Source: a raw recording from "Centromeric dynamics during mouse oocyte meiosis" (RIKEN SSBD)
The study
A collection of confocal time-lapses of mouse oocytes in meiosis, made to look at SUMO, PIAS ligases, Sgo2 and PP2A at centromeres, and at centromeric cohesion.

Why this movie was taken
It is one of several recordings of oocytes expressing mNeonGreen-PIAS(dn)-Rec8f-CENP-C, a dominant-negative PIAS tethered to kinetochores through what is, by its name, a cleavable Rec8 fragment. A parallel set uses a version named non-cleavable (nc). Left panel: fluorescence, a maximum projection of 10 planes 2.6 µm apart; green is mNeonGreen on the fusion, magenta is H2B-mCherry (chromosomes). Right panel: transmitted light, middle plane only. The field is 30 µm, 0.119 µm per pixel. There are 147 frames, about 6.02 min apart, from 0 to 879 min; no clock is printed and the stage at the first frame is not recorded. Six frames are missing and are black. Jumps of the whole field are probably the microscope re-centring on the chromosomes. Images are smoothed, gamma 0.8, with fixed contrast per channel, so a weak channel can show mostly background; bleaching is uncorrected. The projection hides depth.

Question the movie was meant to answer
Where is the fusion signal relative to the chromosomes over time, and how do the chromosomes behave in an oocyte expressing it?

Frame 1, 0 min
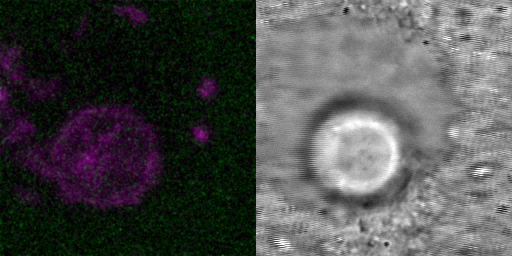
This is a mouse oocyte still arrested in prophase I, with its nucleus, the germinal vesicle (GV), intact: the smooth, organelle-poor nucleoplasm stands out from granular cytoplasm in transmitted light, with a large, round nucleolus inside. H2B-mCherry shows uncondensed chromatin wrapped around that nucleolus as a rim, with further clumps in the nucleoplasm and near the nuclear edge. A surrounded nucleolus is known from other work to mark fully grown, largely transcriptionally silent oocytes competent to resume meiosis.

On resumption, CDK1 normally drives GV breakdown, the chromosomes condense into bivalents, and a spindle aligns them. At anaphase I, separase cleaves Rec8 cohesin along the arms, while Sgo2-PP2A protects centromeric Rec8 so sister chromatids stay paired until meiosis II. SUMO ligases of the PIAS family may tune this centromeric machinery. The fusion should use CENP-C to bring dominant-negative PIAS to kinetochores; its Rec8 linker would presumably let separase release it at anaphase I, limiting interference to the time before then.

The mNeonGreen signal is only scattered noise, with no convincing centromeric foci. The fusion may be scarce, not yet accumulated or too dispersed to detect, so its targeting can't be judged yet.

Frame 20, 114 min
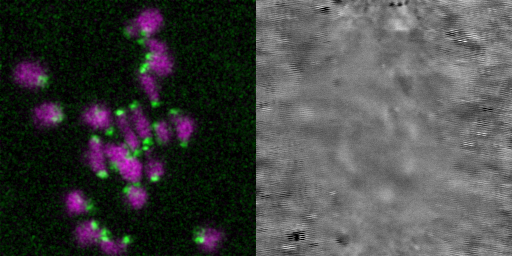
The oocyte has resumed meiosis and entered prometaphase I. The nucleolus is still present at 6 min and gone by 12 min, and granular cytoplasm later surrounds the former GV region, so nuclear breakdown came early, presumably driven by CDK1. The chromatin once wrapped around the nucleolus condenses into irregular masses, which resolve by about 60 min into separate, compact bivalents.

The fusion is now readable: a faint spot or two shows on chromatin at 12 min, many foci by 18 min, and these sharpen into bright spots at the bivalents' edges, as expected for CENP-C targeting to the near-terminal centromeres of mouse chromosomes. Fresh synthesis or better centromere access after breakdown could explain this late appearance.

From about 72 min some bivalents are elongated with foci at opposite ends, suggesting that homologous kinetochores are being pulled apart while arm cohesion holds. By 114 min many crowd centrally, but no plate has formed. Several outlying bivalents point both foci inward, probably drawn toward a young spindle, which is unlabelled. The persistent foci fit an uncleaved linker before anaphase.

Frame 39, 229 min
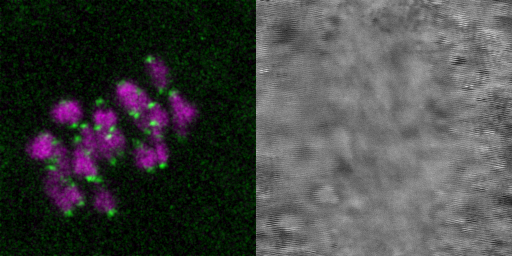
The bivalents are still in prometaphase I, but they have been gathered from a scatter into one loose group, probably as the unlabelled spindle becomes bipolar. At 132 min several still lie far out; by 151-169 min many form an open arc around a chromosome-poor middle. This resembles the belt that bivalents form around the young spindle in other mouse oocyte studies, though the projection hides depth.

Stretching becomes clearer from 169 min. Thin or tapered bivalents carry fusion foci at opposite tips, and one near the group's edge is drawn into a point at 193 and 211 min. Homologous kinetochores are probably under opposing pull, resisted by intact arm cohesion. By 229 min the group is tighter, without distant outliers, but bivalents remain staggered and variously oriented, so there is no metaphase plate.

The fusion stays on centromeres, so its linker looks uncleaved. The somewhat fainter foci could reflect bleaching, and slow alignment alone doesn't indicate a PIAS defect, since normal mouse oocytes take hours to align.

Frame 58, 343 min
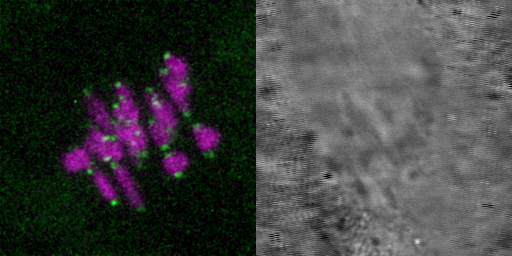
The spindle now seems to be bipolar and bi-orienting the bivalents, although it hasn't held them on one plate. An outlier at 247 min has no distant counterpart by 265 min, and from then to 289 min the bivalents form a slanted band. Many lie side by side across it, with fusion foci at opposite tips, so homologous kinetochores are probably attached to opposite poles. Several are drawn into slim rods, as expected if arm cohesion resists that pull.

The band loosens again from 307 min. By 343 min the long bivalents are strikingly parallel but staggered along their shared axis, two thin ones lying well to one side. Orientation has thus outpaced alignment. Unstable attachments or bivalents still shuttling between poles could explain this, as could a tilted spindle in projection; a PIAS effect can't be assigned without controls.

Homologs remain joined and foci, though dimmer, remain at the tips, so there is no sign of anaphase or linker cleavage.

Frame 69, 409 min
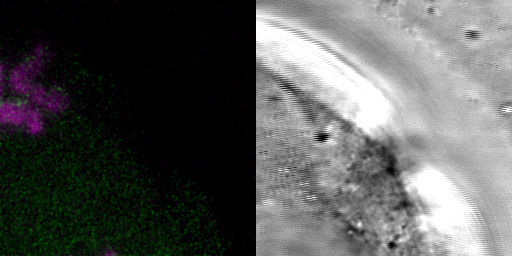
The oocyte enters anaphase I by 403 min, about 6.5 h after nuclear breakdown. Until 397 min the bivalents change from a staggered, parallel array into a rounder group, most simply because the spindle tilts toward the viewing axis: slim rods with fusion foci at both tips at 355 min look shorter and rounder from 373 min, and by 385 min many surround a sparser middle. Part of the stagger at 343 min may therefore have been tilt.

Between 397 and 403 min the roughly 20 bodies become about 30 smaller ones, and the chromosomes spread from about 16 to 23 µm in two groups whose centres lie some 10 µm apart. Total H2B stays within about 5%, so homologs have parted rather than new chromatin entering the field. Separase has presumably cleaved arm Rec8. Other oocytes in this dataset show the same picture at anaphase I.

Fusion foci still mark many separating chromosomes at 403 min but are about 10-20% dimmer, which would fit the start of linker cleavage. By 409 min the cell surface has pulled away from the zona on both sides of a contact point, probably through contraction for cytokinesis. The chromatin is then blurred and cut off, so its weaker foci can't be read.

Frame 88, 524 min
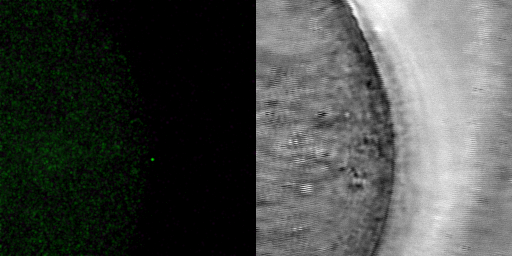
The oocyte is probably completing its first division while the chromosomes slip out of the imaged volume. At 421 min a smooth, rounded lobe abuts the granular cell across a deep cleft, most likely a cytokinetic furrow or the emerging polar body. Two H2B masses about 1 µm apart, cut off by the field edge, lie in the granular part. Too little of them is visible to tell whether both belong to the set the egg keeps. From 427 min no H2B is detected and the field holds only peripheral cytoplasm bounded by a smooth, convex surface, so the microscope lost the chromosomes during this change of shape, and the end of division isn't seen.

At 421 min the packed chromatin carries only weak fusion signal, partly as a band along one edge. In other oocytes of this dataset the cleavable fusion dims as homologs part, whereas the non-cleavable version brightens two- to threefold as chromosomes pack together. The signal here is closer to the cleavable pattern, so separase has probably released much of the fusion, though this rests on one partial view.

Faint mNeonGreen in the cytoplasm fits a soluble fusion pool, autofluorescence or both. The lone dot at 524 min lies just outside the cell and isn't a kinetochore.

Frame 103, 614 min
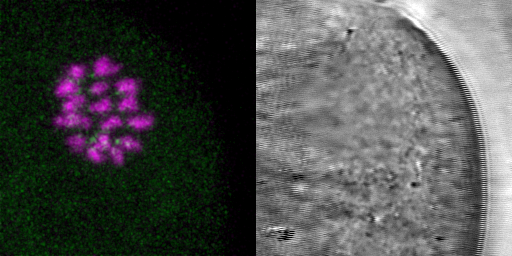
The oocyte has reached a metaphase II plate, seen face-on along the spindle axis, about 3.5 h after its homologs separated. The array is compact, about 11 by 13.5 µm, with some 17-20 separate H2B masses. A mouse oocyte has 20 bivalents in metaphase I and 20 chromatid pairs in metaphase II, so number alone can't set the stage, but these bodies are smaller (about 3.8 µm² against roughly 5 µm² for the end-on bivalents before anaphase), as expected once homologs have parted. The timing fits too: in tracked mouse oocytes, anaphase I, interkinesis and prometaphase II together take about 2.5 h (PMC6680117).

The chromosomes enter from the field edge at 584 min and come fully into view by 614 min while the cell surface shifts with them, so the microscope has re-centred rather than the spindle having travelled. The smoother, organelle-poor cytoplasm around them would fit the spindle.

Weak fusion foci mark some chromosomes, chiefly on one side, at about half their brightness before anaphase. They may be fusion that escaped cleavage, or new fusion loaded after separase was inhibited again, as it is after meiosis I (PMC12436617). No polar body is visible in this small field.

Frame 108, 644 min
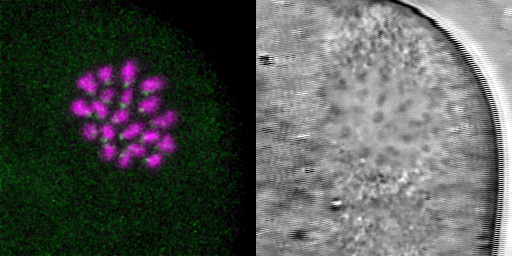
The oocyte is holding its chromosomes in a stable, flat metaphase II plate seen almost face-on. The array loosens from the crowded, slanted arrangement at 620 min into a rounder one by 632 min, probably as the spindle tilts toward the viewing axis, and by 644 min about 20 separate H2B masses can be counted, the number expected for the chromatid pairs left after anaphase I. Many also appear as dark bodies in the single transmitted-light plane, so they lie at nearly the same depth. The organelle-poor zone around them, roughly 13 µm wide with a granular border, is probably the spindle in cross-section.

Weak fusion foci now sit on chromosomes across the array, often on the edge facing inward, so their earlier one-sided distribution was probably tilt or sampling. This would fit centromeres held by the spindle with arms splayed outward. The foci show that some fusion is bound at centromeres after the first division, as uncleaved or newly loaded protein. No chromosome separation occurs here, as expected for an egg that arrests in metaphase II until it is activated.

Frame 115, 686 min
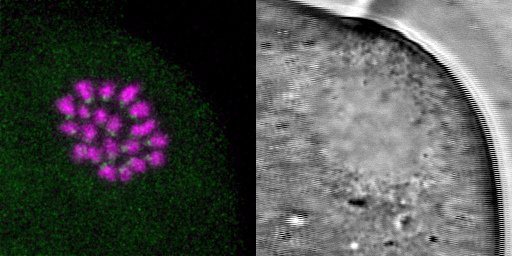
The oocyte is still holding its chromosomes in a stable metaphase II plate seen almost face-on, with no sign of anaphase II. About 20 H2B masses, many of them in recognisably the same neighbour positions, remain in an array about 11.5 by 15 µm, including after the 24 min gap between 656 and 680 min. Spindle forces therefore seem balanced enough to stop chromosomes exchanging places, unlike the restless bivalents of prometaphase I. That steadiness fits other mouse eggs, in which attachments become stable by the end of prometaphase II (PMC6680117). Many peripheral masses point outward, with weak fusion foci mostly on their inner edges, so some fusion sits at the centromeres of these chromatid pairs.

At 686 min the organelle-poor zone persists, but the dark chromosome bodies have largely left the single transmitted-light plane. That plane now probably cuts through the spindle on one side of the plate, supporting an end-on spindle; the shifted cell edge suggests movement or refocusing. Early separation along the viewing axis could also empty this plane, but the H2B masses haven't increased in number.

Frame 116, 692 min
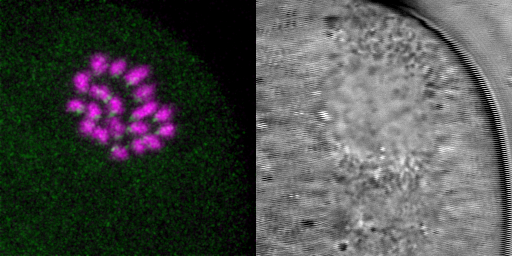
The oocyte keeps its metaphase II plate intact, and this interval makes hidden early separation along the viewing axis less likely. The H2B masses still number about 20, in an array about 11 by 14 µm, and most can be matched to the same neighbours. The projection spans about 23 µm in depth, so two sets parting along the viewing axis should begin to show as extra or doubled masses, and none appear.

Small rearrangements remain: two inner masses now merge into one elongated shape, several others look longer, and a gap opens beside the middle of the array. A slight tilt of the plate, or chromosomes rocking on their spindle attachments, would explain this. The array, the organelle-poor zone and the cell edge shift together, so the oocyte or field moved, not the spindle within the cytoplasm.

Weak fusion foci persist on many chromosomes, so some fusion is still bound at centromeres.

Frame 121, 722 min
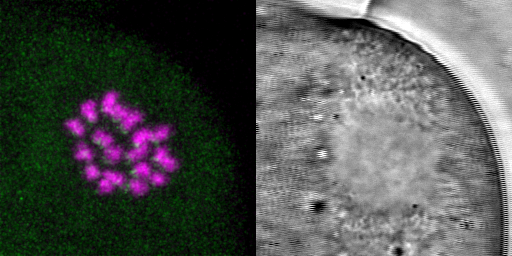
The oocyte keeps its chromosomes on a stable metaphase II plate still seen nearly end-on, and there is no anaphase II by 722 min. About 20 H2B masses, some touching or overlapping in projection, stay within an array about 11 by 15 µm. Within it they make modest adjustments: the inner crowd at 692-698 min thins from 704 min, leaving a few masses inside an irregular ring by 722 min. Small tilts of the plate, together with chromosomes rocking on their attachments, probably explain this, since no second set appears.

By 722 min the organelle-poor zone is smooth and sharply bordered, with no dark chromosome bodies, so the transmitted-light plane probably lies beside the plate, in the spindle. The cell surface's appearance also alternates between frames, pointing to focus or oocyte movement.

Weak fusion foci persist, mostly at inward-facing edges, at a nearly steady brightness since 644 min. A steady level suggests that whatever fusion survived or reloaded after anaphase I is not being cleaved further, as expected while separase stays inhibited during metaphase II arrest (PMC12436617).

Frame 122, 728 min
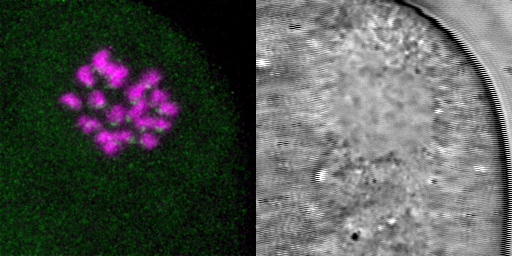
The oocyte still holds its chromosomes on one metaphase II plate, with no sign of anaphase II. The H2B array keeps its size of about 11.5 by 14.5 µm and most neighbours remain recognisable. It shifts about 5 µm together with the organelle-poor zone and the cell surface, so the oocyte or field moved and the spindle did not move toward the cortex.

Within the plate, two inner masses that touched at 722 min now stand apart, while those on the cortical side crowd into an almost continuous chain. Such small shifts without exchange of places probably reflect a slight tilt plus chromosomes rocking on their attachments.

Faint dark bodies reappear in the organelle-poor zone, so the single transmitted-light plane is probably nearer the plate again. That supports focus change, rather than chromosome separation, as the reason it emptied earlier. Weak fusion foci persist at several chromosome edges, so some fusion remains bound.

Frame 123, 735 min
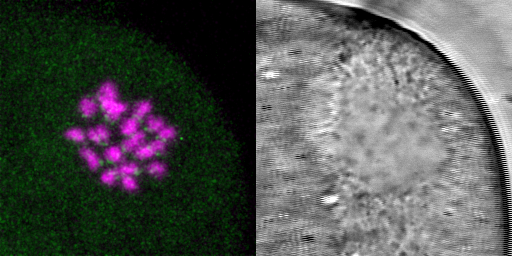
The oocyte is still holding one intact plate, with no anaphase. About 20 H2B masses stay within an array about 13 µm across, and most keep the same neighbours. The array, the organelle-poor zone and the cell surface shift together by roughly 4 µm, so the spindle hasn't moved relative to the cortex.

Within the plate, three masses that were clumped at the edge farthest from the nearby cortex now spread apart, a peripheral neighbour looks longer, and the array becomes slightly rounder. A small change in spindle tilt probably accounts for most of this, with chromosomes rocking on their attachments. Dark chromosome bodies remain faintly visible in the organelle-poor zone, so the plate is still near the transmitted-light plane.

Weak fusion foci persist at chromosome edges and in the narrow gaps between masses, so some centromeric fusion remains uncleaved or has rebound. A small bright dot just outside the array has no H2B beside it; seen in one frame, it is more likely noise or an aggregate than a detached kinetochore.

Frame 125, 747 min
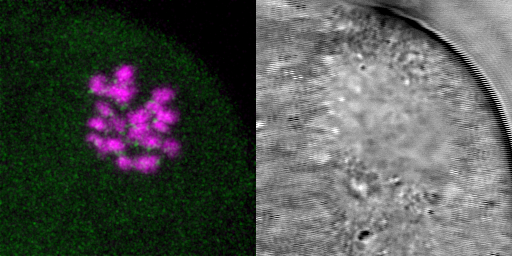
The oocyte still holds a single metaphase II plate without anaphase II, but the chromosomes are bunching within it. Several central H2B masses merge in projection, and a gap opens between a cluster of three at one edge and the rest. This clustering is already present at 741 min. The array itself keeps almost the same outline, about 11 by 14 µm at both 735 and 747 min, so tilt need not be large and real bunching is as likely, with chromosomes shifting on their spindle attachments. The masses don't scatter or form a second set, so this isn't segregation.

Dark chromosome bodies are clear in the organelle-poor zone at 741 min and blurred by 747 min, consistent with the plate tilting slightly or shifting out of the transmitted-light plane.

Weak fusion foci persist in gaps between masses and at some outer edges, so some fusion remains at centromeres. The isolated dot at 735 min doesn't recur, which favours noise over a detached kinetochore.

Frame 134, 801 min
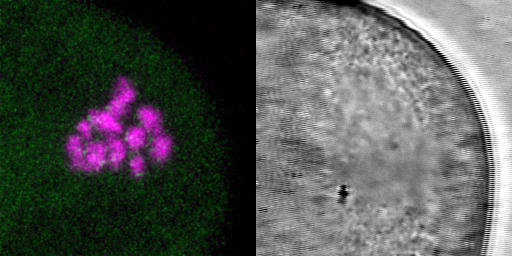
The oocyte is still not in anaphase II, but its metaphase II plate is becoming less orderly. An elongated H2B mass stands off one edge at 771 min, two flank the same side at 783 min, and by 795-801 min another protrudes toward the opposite side, making the outline roughly triangular. Tilt alone would narrow the array, yet apart from a brief narrowing at 753 min it stays about 11 by 13-14 µm, so the clustering at 747 min may have begun a real rearrangement. Loosened attachments, or weakening centromeric cohesion as the egg stays arrested, are possible causes, but rotation in projection may contribute. Stray chromosomes also appear at this stage in other oocytes of the dataset, with either form of the linker, so they can't be tied to cleavage of this fusion.

Masses merge and part without forming two sets. The array's centre remains about 11 µm from the nearest cell surface, so the spindle hasn't visibly moved.

Weak fusion foci persist among the chromosomes and at one outlying mass's outer edge, so some fusion remains bound.

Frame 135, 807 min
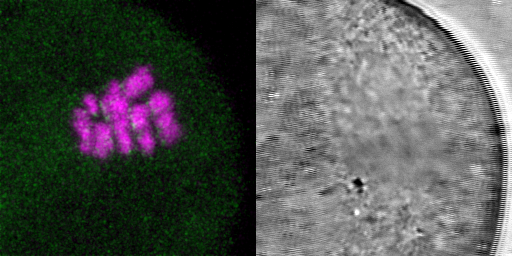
The oocyte's chromosomes have taken on a common orientation within 6 min, most simply because the metaphase II spindle is tilting out of its end-on view. At 801 min many H2B masses were rounded and one protruded from a triangular group. By 807 min several are elongated and lie side by side with their long axes roughly parallel, and the protruding mass sits closer to its neighbours. Part of the disorder I read as rearrangement at 801 min may therefore have been rotation in projection.

Chromatid pairs seen from the side of the plate, with their arms extending along or across the spindle, would look like this. Sister chromatids starting to separate could also lengthen the masses, yet no gap splits them into two sets and the array still spans only about 10 by 13 µm.

Weak fusion signal persists in gaps between masses but isn't resolved at rod tips, so it can't show whether sister kinetochores are being pulled apart.

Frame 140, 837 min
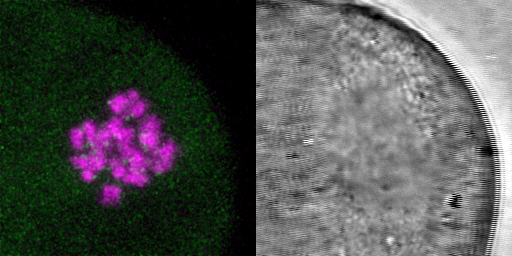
The oocyte still hasn't entered anaphase II. The parallel look at 807 min proved brief, most simply because the plate swung back toward an end-on view: by 813 min most H2B masses are rounder, and by 831 min roughly 18-20 stand largely separate in a diamond-shaped array about 11 by 15 µm. Separated sister chromatids should have given about twice as many bodies or two sets, as homologs did at 403 min, so the elongated masses at 807 min were probably not early segregation.

Tilt doesn't easily explain everything. One mass stands clear of the edge at 819 min, and by 837 min a mass on the side farthest from the upper cortex and a small cluster opposite it have opened gaps from a re-crowded centre. Some chromosomes are probably positioned loosely, through unstable attachments or weakening cohesion, though depth hidden by projection could exaggerate these gaps.

The array's centre stays about 12 µm from the nearest surface. Weak fusion foci persist in the gaps and at some chromosome edges, so some fusion is still bound.

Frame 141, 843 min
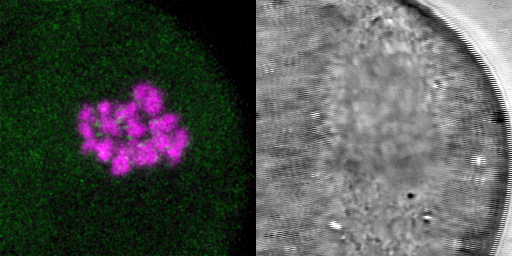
The oocyte keeps its chromosomes in one metaphase II group without anaphase II, and the gaps seen at 837 min have largely closed within 6 min. The mass that stood clear now adjoins its neighbours, and the cluster opposite is a compact knob at the edge. The array as a whole is only slightly narrower, about 10.7 by 14 µm, so tilt may contribute but chromosomes being drawn back by their spindle attachments is at least as likely. Either way, this quick reversal weakens my suggestion of progressive loss of cohesion at 837 min.

The array and organelle-poor zone remain about as far from the nearest cell surface, so most of the displacement is probably oocyte or field movement.

Weak fusion foci are clearest in the small gaps inside the array, consistent with inward-facing centromeres that still hold some fusion.

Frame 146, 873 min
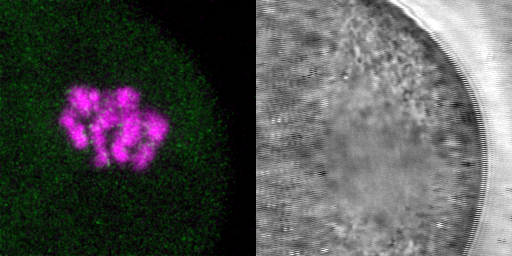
The oocyte still holds one metaphase II group without anaphase II, but individual chromosomes on the side away from the nearest cortex shift in and out of it. A small H2B mass there begins to stand off at 849 min, is almost detached by 861 min, and adjoins its neighbours again by 867-873 min. Tilt alone would shift neighbours together, so this chromosome was probably moving on its attachments, though hidden depth could exaggerate the gap. Its return again argues against steady loss of cohesion.

By 873 min the array is about 13 by 10 µm and several masses look elongated, side by side, with clefts between them. As at 807 min, a tilted plate is the simplest explanation, because no second set appears. The array's centre stays about 12 µm from the nearest surface, so the spindle hasn't visibly moved.

Weak fusion foci persist in clefts and at some edges, so some fusion remains bound. The continued lack of anaphase is what metaphase II arrest predicts in an egg that hasn't been activated.

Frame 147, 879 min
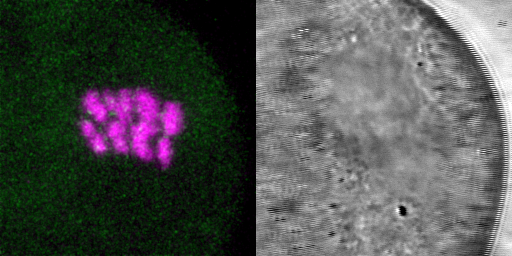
The movie ends with the oocyte still holding one chromosome group, most likely in metaphase II arrest, and no clear anaphase II. Between 873 and 879 min the H2B array flattens slightly, from about 13.5 by 10 µm to 13.5 by 9 µm, and its masses fall into two loose rows with small clefts between them. Sister chromatids beginning to part could give that look. The rows still touch and no open midzone forms, however, so the near and far sides of a tilting plate are the simpler reading.

The organelle-poor zone supports tilt or refocusing: it lay toward one side of the chromosomes and now lies toward the other, as if the transmitted-light plane cuts the opposite half-spindle. The array's centre stays about 12-13 µm from the nearest surface.

Weak fusion foci remain in the clefts. Nearly 8 h after homologs separated, the egg has kept a plate and some centromeric fusion. Every oocyte in this set carries dominant-negative PIAS, so the plate's restlessness can't be attributed to PIAS inhibition.

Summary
In this oocyte, meiotic resumption replaces the nucleus with a spindle that bi-orients bivalents, separates homologs and then holds a metaphase II plate. The GV was intact at 0 min and the nucleolus gone by 12 min. Compact bivalents had resolved by about 60 min, with fusion foci at their centromeric ends. From about 72 to 343 min bivalents stretched with foci at opposite tips, so homologous kinetochores were probably under opposing pull. They became parallel but stayed staggered, and by 385 min surrounded a sparser middle, probably a tilted spindle.

Anaphase I began between 397 and 403 min, about 6.5 h after nuclear breakdown: about 20 bodies became about 30 smaller ones in two groups some 10 µm apart. The surface pulled in at 409 min, and at 421 min a rounded lobe met the cell across a cleft, probably a furrow or polar body. Chromosomes were out of view from 427 min and returned at 584-614 min as about 20 smaller bodies, presumably chromatid pairs on a metaphase II plate. It was steady until about 740 min, less orderly afterwards, and showed no anaphase II by 879 min.

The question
Largely answered for this oocyte. The fusion shows no foci at 0 min, a faint spot on chromatin at 12 min, and marks bivalent tips clearly through metaphase I while dimming slowly. Foci still mark chromosomes at 403 min but are 10-20% dimmer, and only weak signal covers the packed chromatin at 421 min. In three other oocytes with this fusion, foci dim as homologs part; in two with the non-cleavable version they brighten two- to threefold as chromosomes pack after anaphase. Partial cleavage by separase is therefore the best reading, though here it rests on few, partly cropped frames. From 614 to 879 min foci persist at about half their earlier brightness, as uncleaved or reloaded fusion. Non-cleavable foci are also dim at this stage, so late brightness doesn't measure cleavage.

Chromosomes align loosely but separate and form a second plate. No oocyte without dominant-negative PIAS was available, so no behaviour can be assigned to PIAS inhibition.

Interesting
1. Fusion signal behaves differently through anaphase I with the two linkers: it falls when cleavable and brightens when non-cleavable. The fusion may report separase activity at centromeres, and its later foci may be protein loaded after separase is inhibited again. Confidence is moderate, from four and two oocytes with bleaching uncorrected. Test with 3D intensity per kinetochore, separase inhibition, and photobleaching of foci in metaphase II.

2. Bivalents become parallel before they align (307-343 min). Bi-orientation may outpace congression, through unstable attachments or imbalanced forces. Confidence is moderate for the order, low for the cause, because tilt contributes and similar staggered, parallel bivalents occur with the non-cleavable fusion. Test with 3D kinetochore tracking, labelled microtubules and cold-stable attachment assays against uninjected oocytes.

3. Single chromosomes leave the metaphase II group and return (837-873 min), although attachments in other mouse eggs are stable by then (PMC6680117). Attachments or centromeric cohesion may be loose. Confidence is low to moderate: projection can exaggerate gaps, and stray chromosomes occur with both linkers. Test with finer z-sampling, inter-kinetochore distances, chromosome spreads for separated chromatids, and oocytes lacking the dominant-negative PIAS.

